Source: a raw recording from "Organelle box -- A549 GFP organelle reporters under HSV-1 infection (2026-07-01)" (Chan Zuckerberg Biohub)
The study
Live A549 human lung adenocarcinoma cells, each well carrying one GFP-tagged organelle marker, are filmed uninfected or infected with mCherry-tagged herpes simplex virus 1 (HSV-1) at MOI 3. This marker has 9 uninfected fields (well A6) and 16 infected fields (well B6).

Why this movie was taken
It is one uninfected control field from well A6, for comparison with the infected well; it was not chosen for what it shows and may be uneventful. Top left: GFP-tagged CLTA, a marker for clathrin-coated vesicles, as a maximum projection that may not span the cells' whole depth. Top right: label-free phase reconstructed from brightfield. Bottom left: the virus's mCherry channel; no virus was added to this well. Bottom right: Hoechst (DNA). The last three are single planes. Spinning-disk confocal, 0.351 µm per pixel. Only 7 frames, at 0, 3, 6, 9, 12, 15 and 18 h after virus was added to the infected wells, so cells can move, divide or detach unseen between frames. Fluorescence has fixed contrast and gamma 0.7; the brightest parts can saturate. Bleaching, drift and focus are uncorrected. Fields of one well may overlap and are not independent replicates.

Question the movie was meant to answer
Without virus, what do the CLTA signal, the cells and their nuclei look like over 18 h, and does anything change?

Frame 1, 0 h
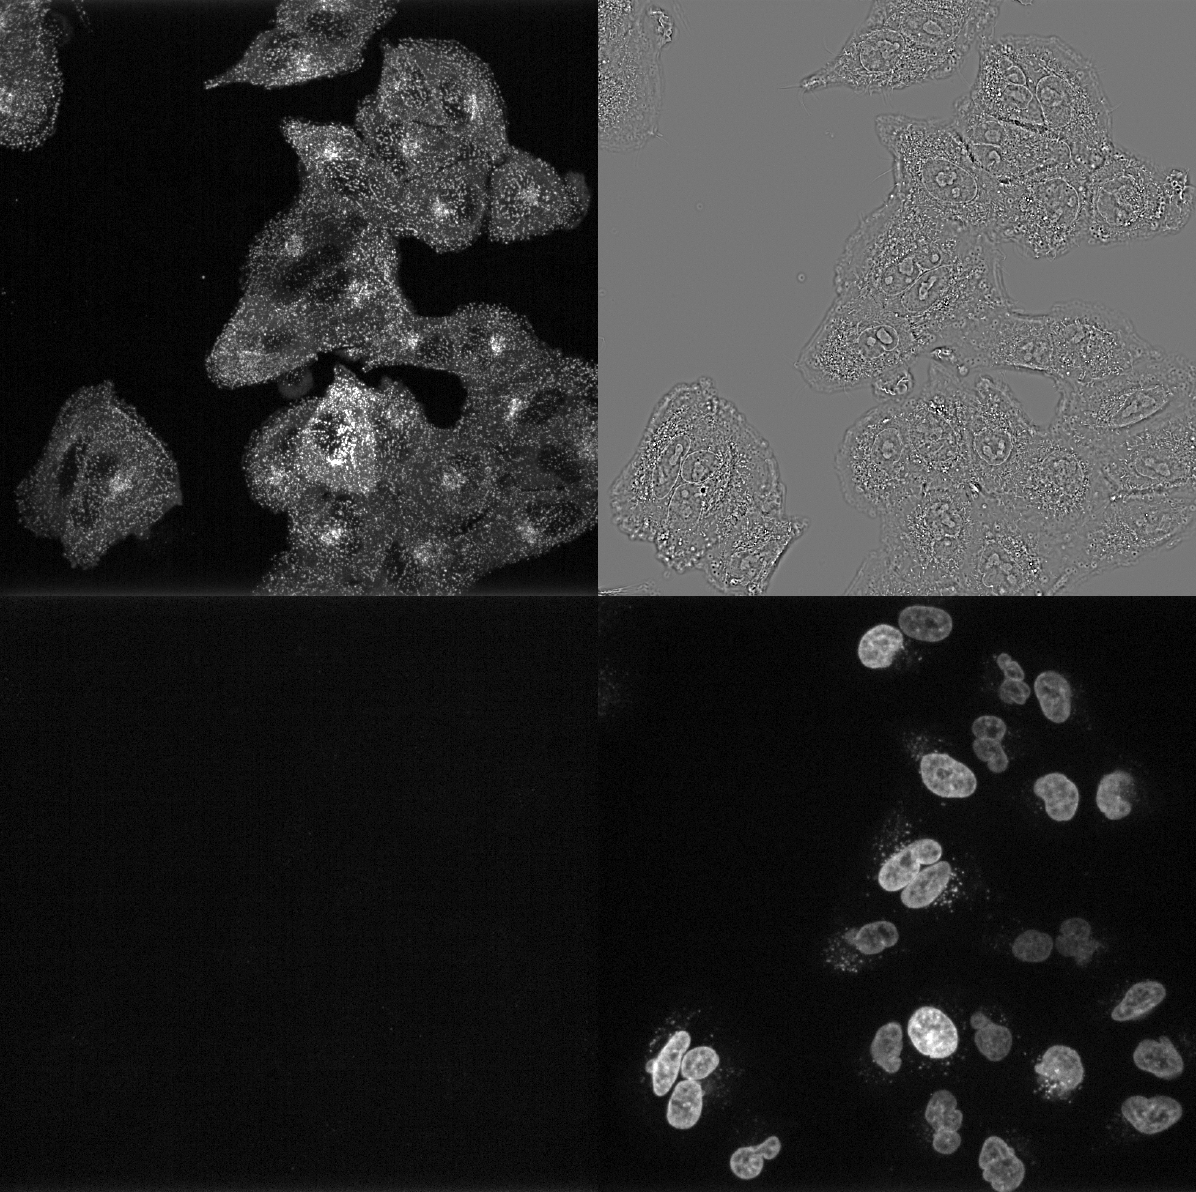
These A549 lung epithelial cells are spread, interphase and uninfected, and they set the baseline for what HSV-1 might later change in clathrin traffic. CLTA is a clathrin light chain. With heavy chains it forms the coats that bud vesicles inward from the plasma membrane and outward from the trans-Golgi network and endosomes, each coat typically lasting from seconds to a few minutes. Frames 3 h apart therefore report where the clathrin pool sits, not individual budding events.

Most cells show both pools: CLTA puncta scattered out to their margins, probably coated pits and vesicles, and a brighter cluster beside the nucleus, probably at the trans-Golgi and recycling endosomes. One cell in the lower island has far more CLTA signal and also the brightest nucleus; it may be thicker, express more marker or hold replicated DNA.

The cells form flat, cohesive islands with open substrate between them, and phase shows intact nuclei with clear nucleoli. No mitotic figure is evident, but many nuclei are lobed or grouped in twos and threes, suggesting earlier faulty divisions in this cancer line; virus cannot be the cause here. Hoechst dots outside nuclei are probably dye in acidic vesicles, though mitochondrial DNA is possible. The mCherry channel is dark, as expected.

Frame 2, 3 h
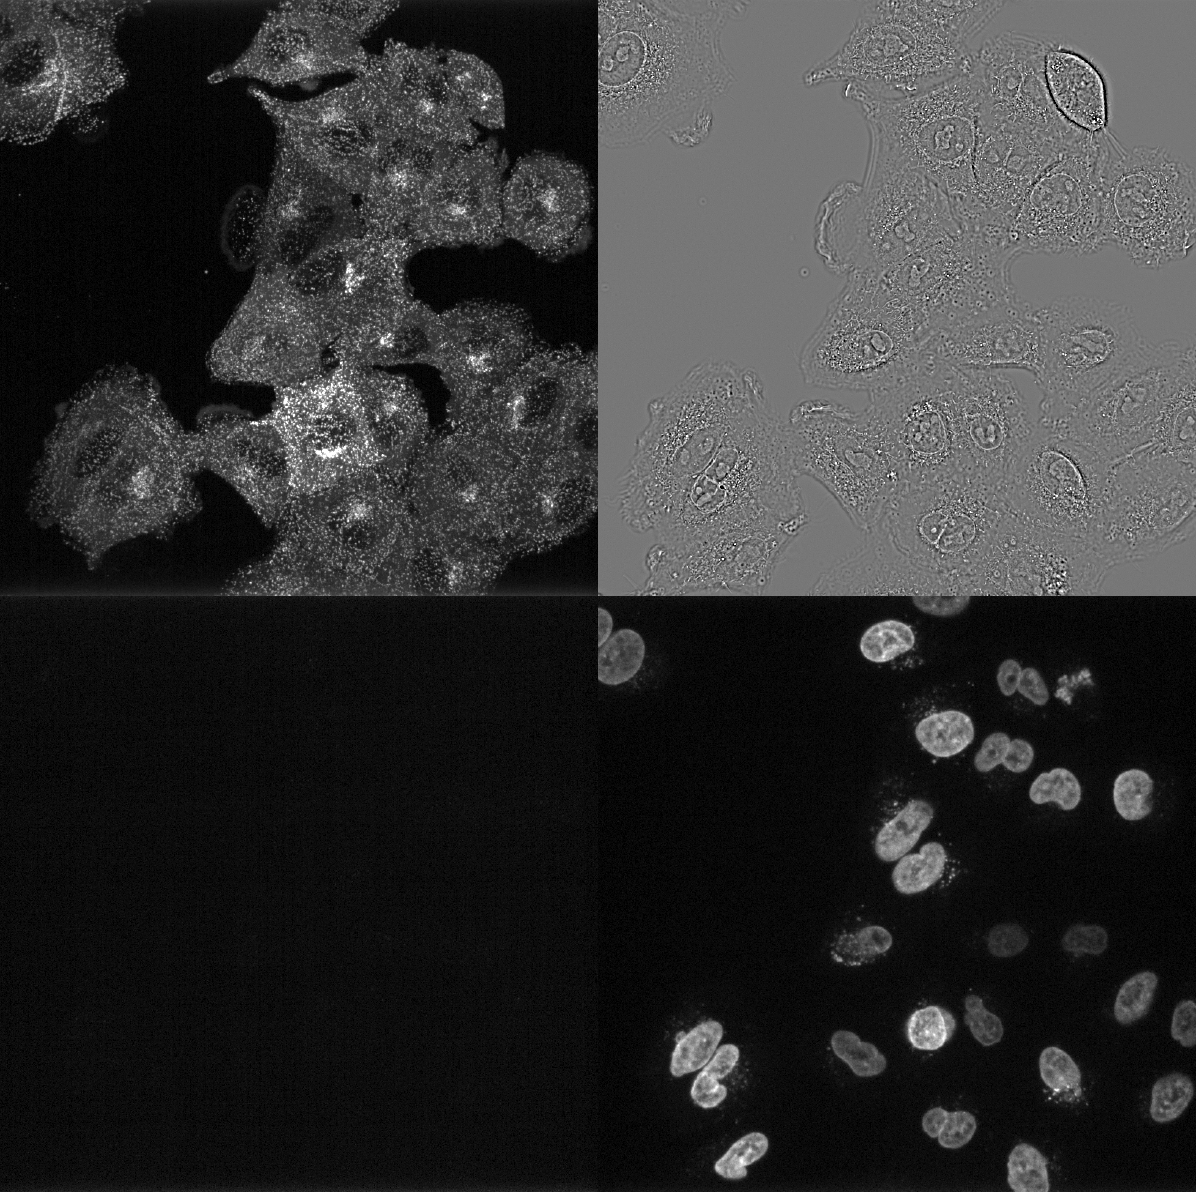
One cell in the upper island has entered mitosis, so this uninfected population is still cycling. Its oval interphase nucleus has been replaced by an irregular clump of condensed chromosomes without a smooth nuclear outline, probably prometaphase, and the cell has drawn in to a thick, high-contrast spindle shape. Its CLTA now includes two bright foci close to the chromosomes. In other cells clathrin binds spindle microtubules, but these could equally be Golgi or endosome clusters near the poles.

The other cells keep scattered puncta and a juxtanuclear cluster, so clathrin's distribution is broadly stable while they migrate. A cell from the lower island has spread a lamella outward and now reaches the formerly isolated group, and another extends a curled, ruffle-like edge. The mCherry channel stays dark.

Several nuclear groups have changed shape, with apparent triplets now reading as pairs, so some of the earlier "separate" nuclei were probably lobes in one optical plane, which weakens the faulty-division reading.

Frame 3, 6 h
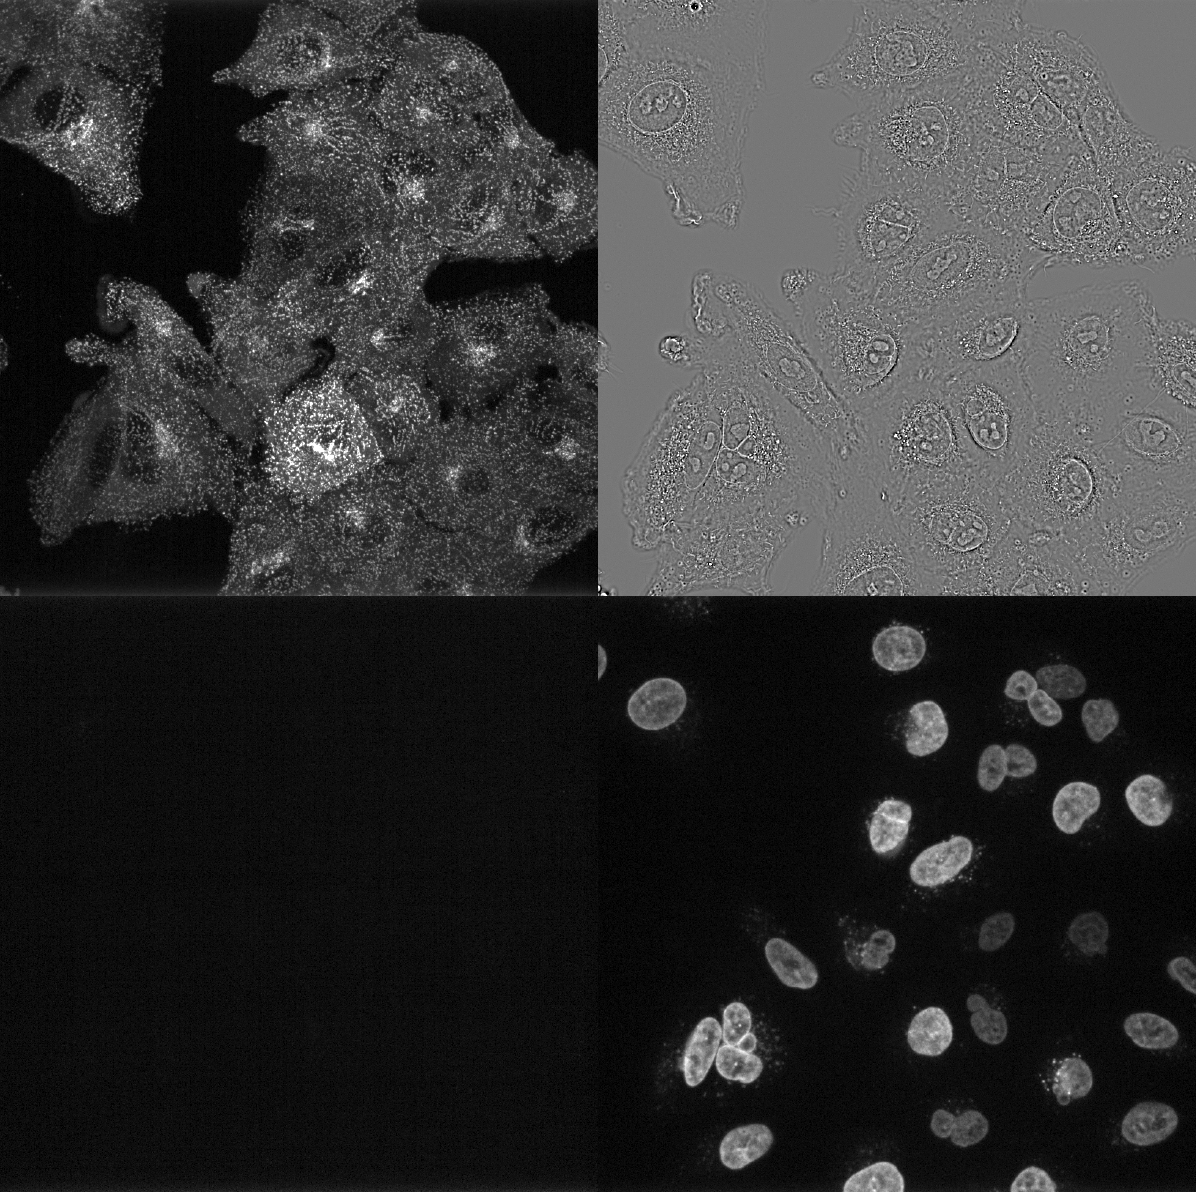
The cell caught in mitosis at 3 h has divided, and both daughters have returned to interphase. Where the condensed chromosomes were, two smooth nuclei now sit apart. Both are dimmer than most neighbours, which fits each inheriting half of the DNA, though a single optical plane cannot measure content. The daughters have flattened back into the upper island along a shared border, and each appears to have rebuilt a juxtanuclear CLTA cluster. This fits Golgi and endosome reassembly after division, but does not settle what the mitotic foci were.

The lower-island cell that spread outward has migrated on, carrying its nucleus roughly 35 µm in 3 h. It is now elongated alongside the isolated group, with its nucleus near mid-cell and its CLTA cluster ahead of the nucleus, facing the ruffled front. That order fits a Golgi and endosome region oriented toward the direction of migration.

Clathrin's two-pool layout persists. Puncta form radial streaks in several cells, perhaps following cytoskeletal tracks, although movement during z-stack acquisition could contribute. The CLTA-rich cell remains interphase, but its nucleus no longer stands out, weakening the replicated-DNA explanation. mCherry remains dark.

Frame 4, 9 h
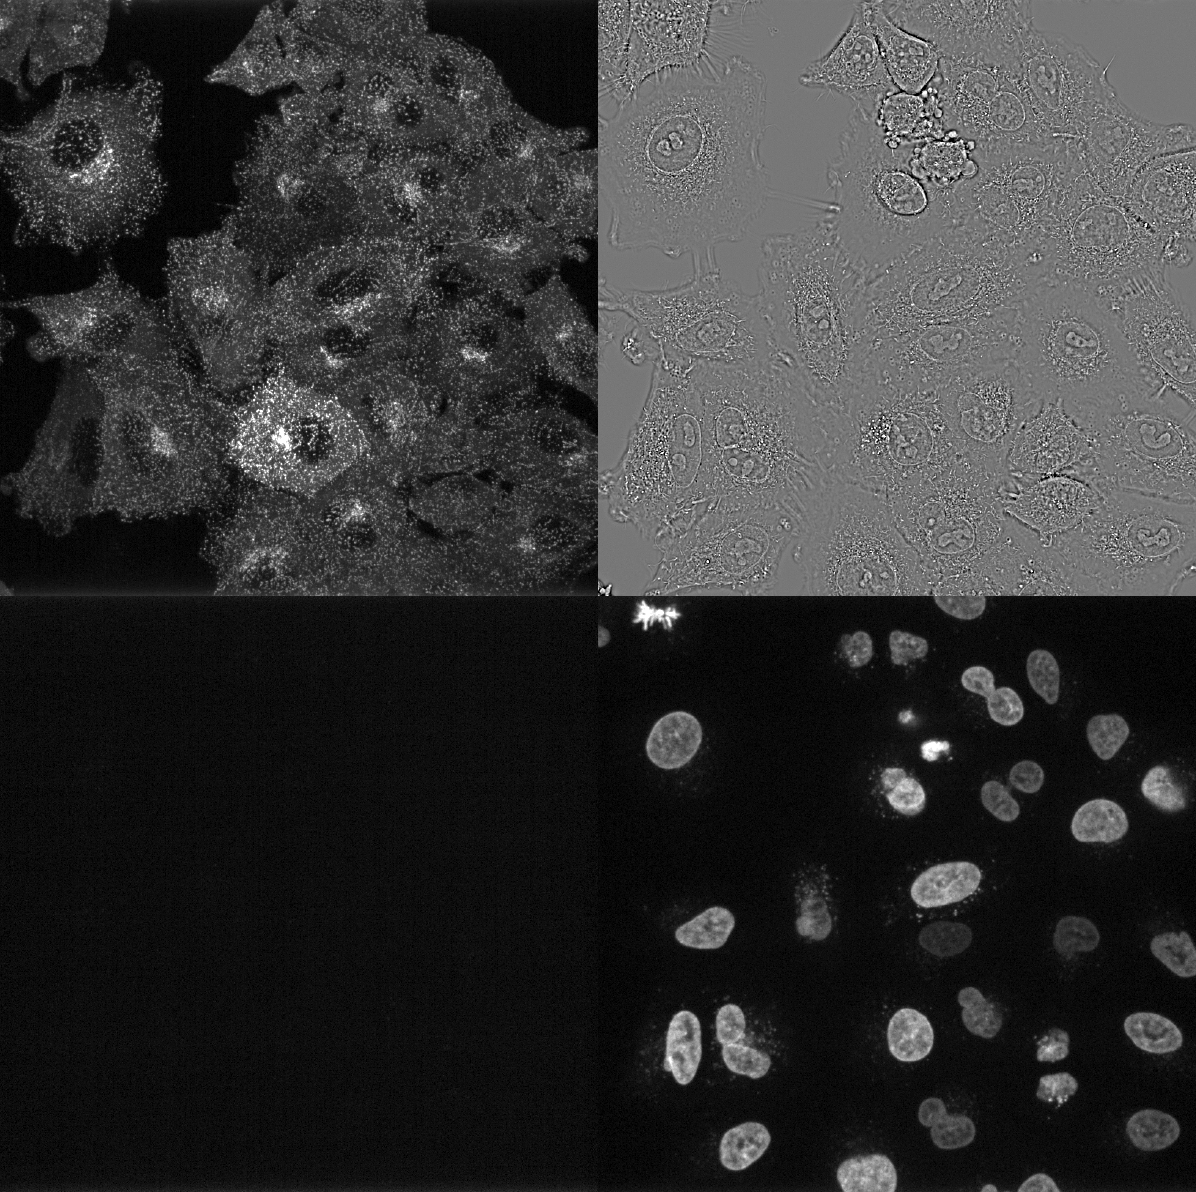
The uninfected population is in a burst of division. Two cells have each become a pair since 6 h, one at the upper island's top edge and one deep in the lower island. Both pairs have small, crumpled nuclei and a fresh border between sisters, which fits early G1 with nuclei still re-expanding. In a third cell, beside the far-left cell, condensed chromosomes with projecting arms mark prometaphase or metaphase; fine fibres at its edge are probably retraction fibres anchoring it to the substrate.

Just below the upper pair, two rounded, blebbing bodies hold compact, unequal chromatin masses where a single nucleus lay at 6 h. Late mitosis with polar blebbing is likely, but apoptosis is possible, and their weak CLTA could reflect height above the imaged planes.

Elsewhere, CLTA keeps its two pools. In the CLTA-rich cell, still in interphase, the bright cluster now sits clearly beside the nucleus. The elongated migrant has spread broadly into open space. mCherry stays dark, so mitotic rounding and blebbing here need no virus.

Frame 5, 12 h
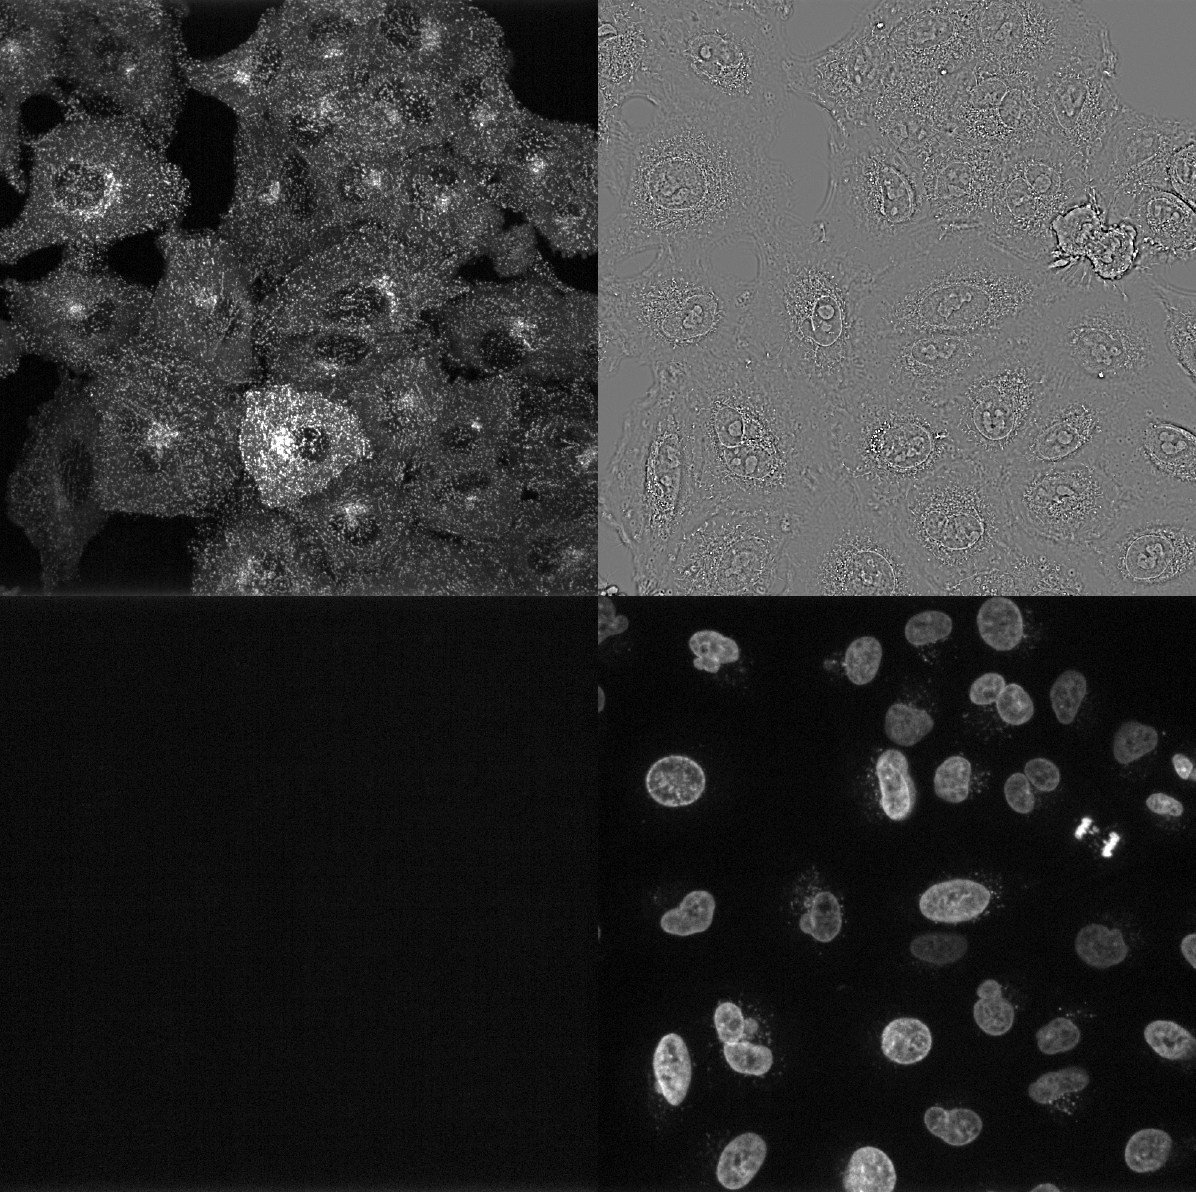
The division burst continues, and the ambiguous cell from 9 h has resolved. Two smooth interphase nuclei now lie in flattened cells where the blebbing bodies were, so that was late mitosis and the apoptosis alternative can be dropped. The lower-island sisters have also re-expanded their nuclei and flattened. The prometaphase cell has left mitosis: a spread cell with a lobed nucleus and small attached fragments, which could reflect imperfect segregation, now occupies its place. Whether it divided is unclear. The cell beside it has a nucleus less than half as bright, matching the neighbour that already bordered it at 9 h, so a sister may lie outside the field, or the cell may have exited mitosis undivided.

At the upper island's right side, a new cell is in late anaphase or telophase. Its chromosome sets have parted as a furrow pinches the rounded body, with faint chromatin between them, probably lagging chromosomes. Its CLTA is dim and diffuse, perhaps because the cell stands above the imaged planes. Two small nuclei beside it probably mark another division.

In the far-left cell, CLTA now wraps around more of a rounder nucleus with granular, rim-enriched chromatin, possibly approaching prophase. Clathrin elsewhere is stable, and mCherry stays dark.

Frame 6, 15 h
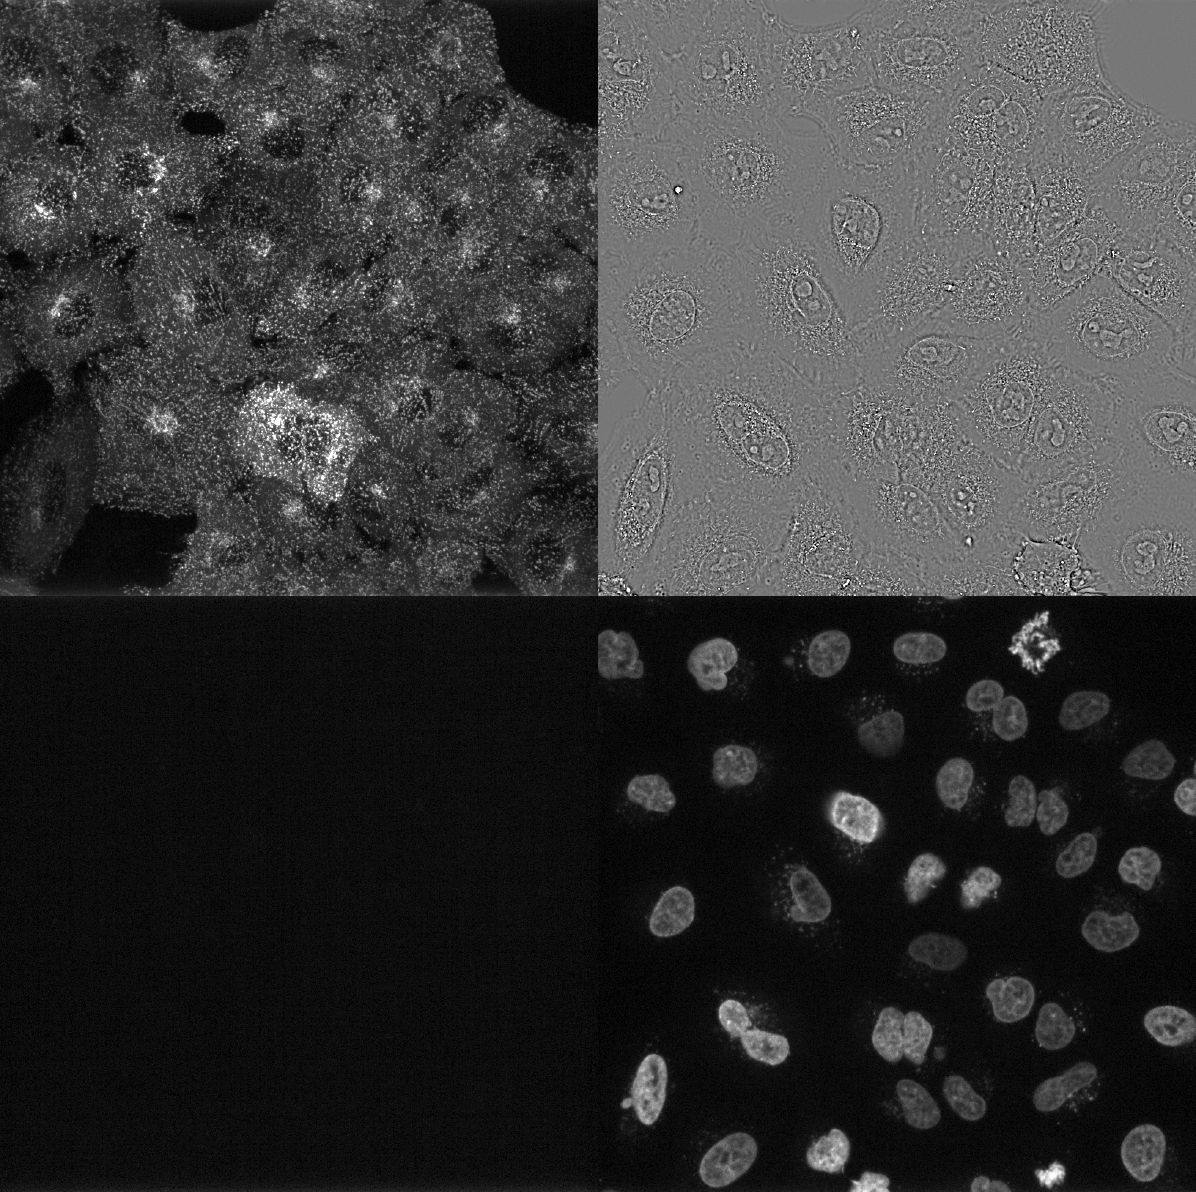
The uninfected cells keep dividing, and the once-separate islands have nearly closed into one sheet, now covering about 92% of the field. The far-left cell has become two, each with a nucleus and a CLTA cluster, supporting the tentative prophase reading. In mid-field and at the lower edge, large nuclei have each given way to two smaller, crumpled ones, probably early G1 daughters. Two cells that had carried paired or lobed nuclei around one CLTA cluster have also become separate cells, each with one nucleus and its own cluster; division during the gap is likely, so a lobed nucleus does not by itself mark a cell that has stopped cycling.

The 12 h anaphase/telophase pair has re-formed nuclei and begun to flatten. A faint chromatin body beside one daughter fits a micronucleus formed from the lagging chromatin.

The CLTA-rich cell now holds two abutting nuclei, probably after mitosis, with a small chromatin body beside them. Its strong CLTA surrounds both, so sisters may have shared the pool, but no clear border excludes a binucleate cell or a deeply cleft nucleus.

In the upper island, chromosomes form a hollow rosette, which fits prometaphase or metaphase viewed along the spindle axis. Another cell, near the lower edge, is rounded with compact chromatin, probably mitotic.

Interphase cells retain scattered puncta and juxtanuclear clusters, so crowding has not visibly reorganised clathrin. mCherry stays dark.

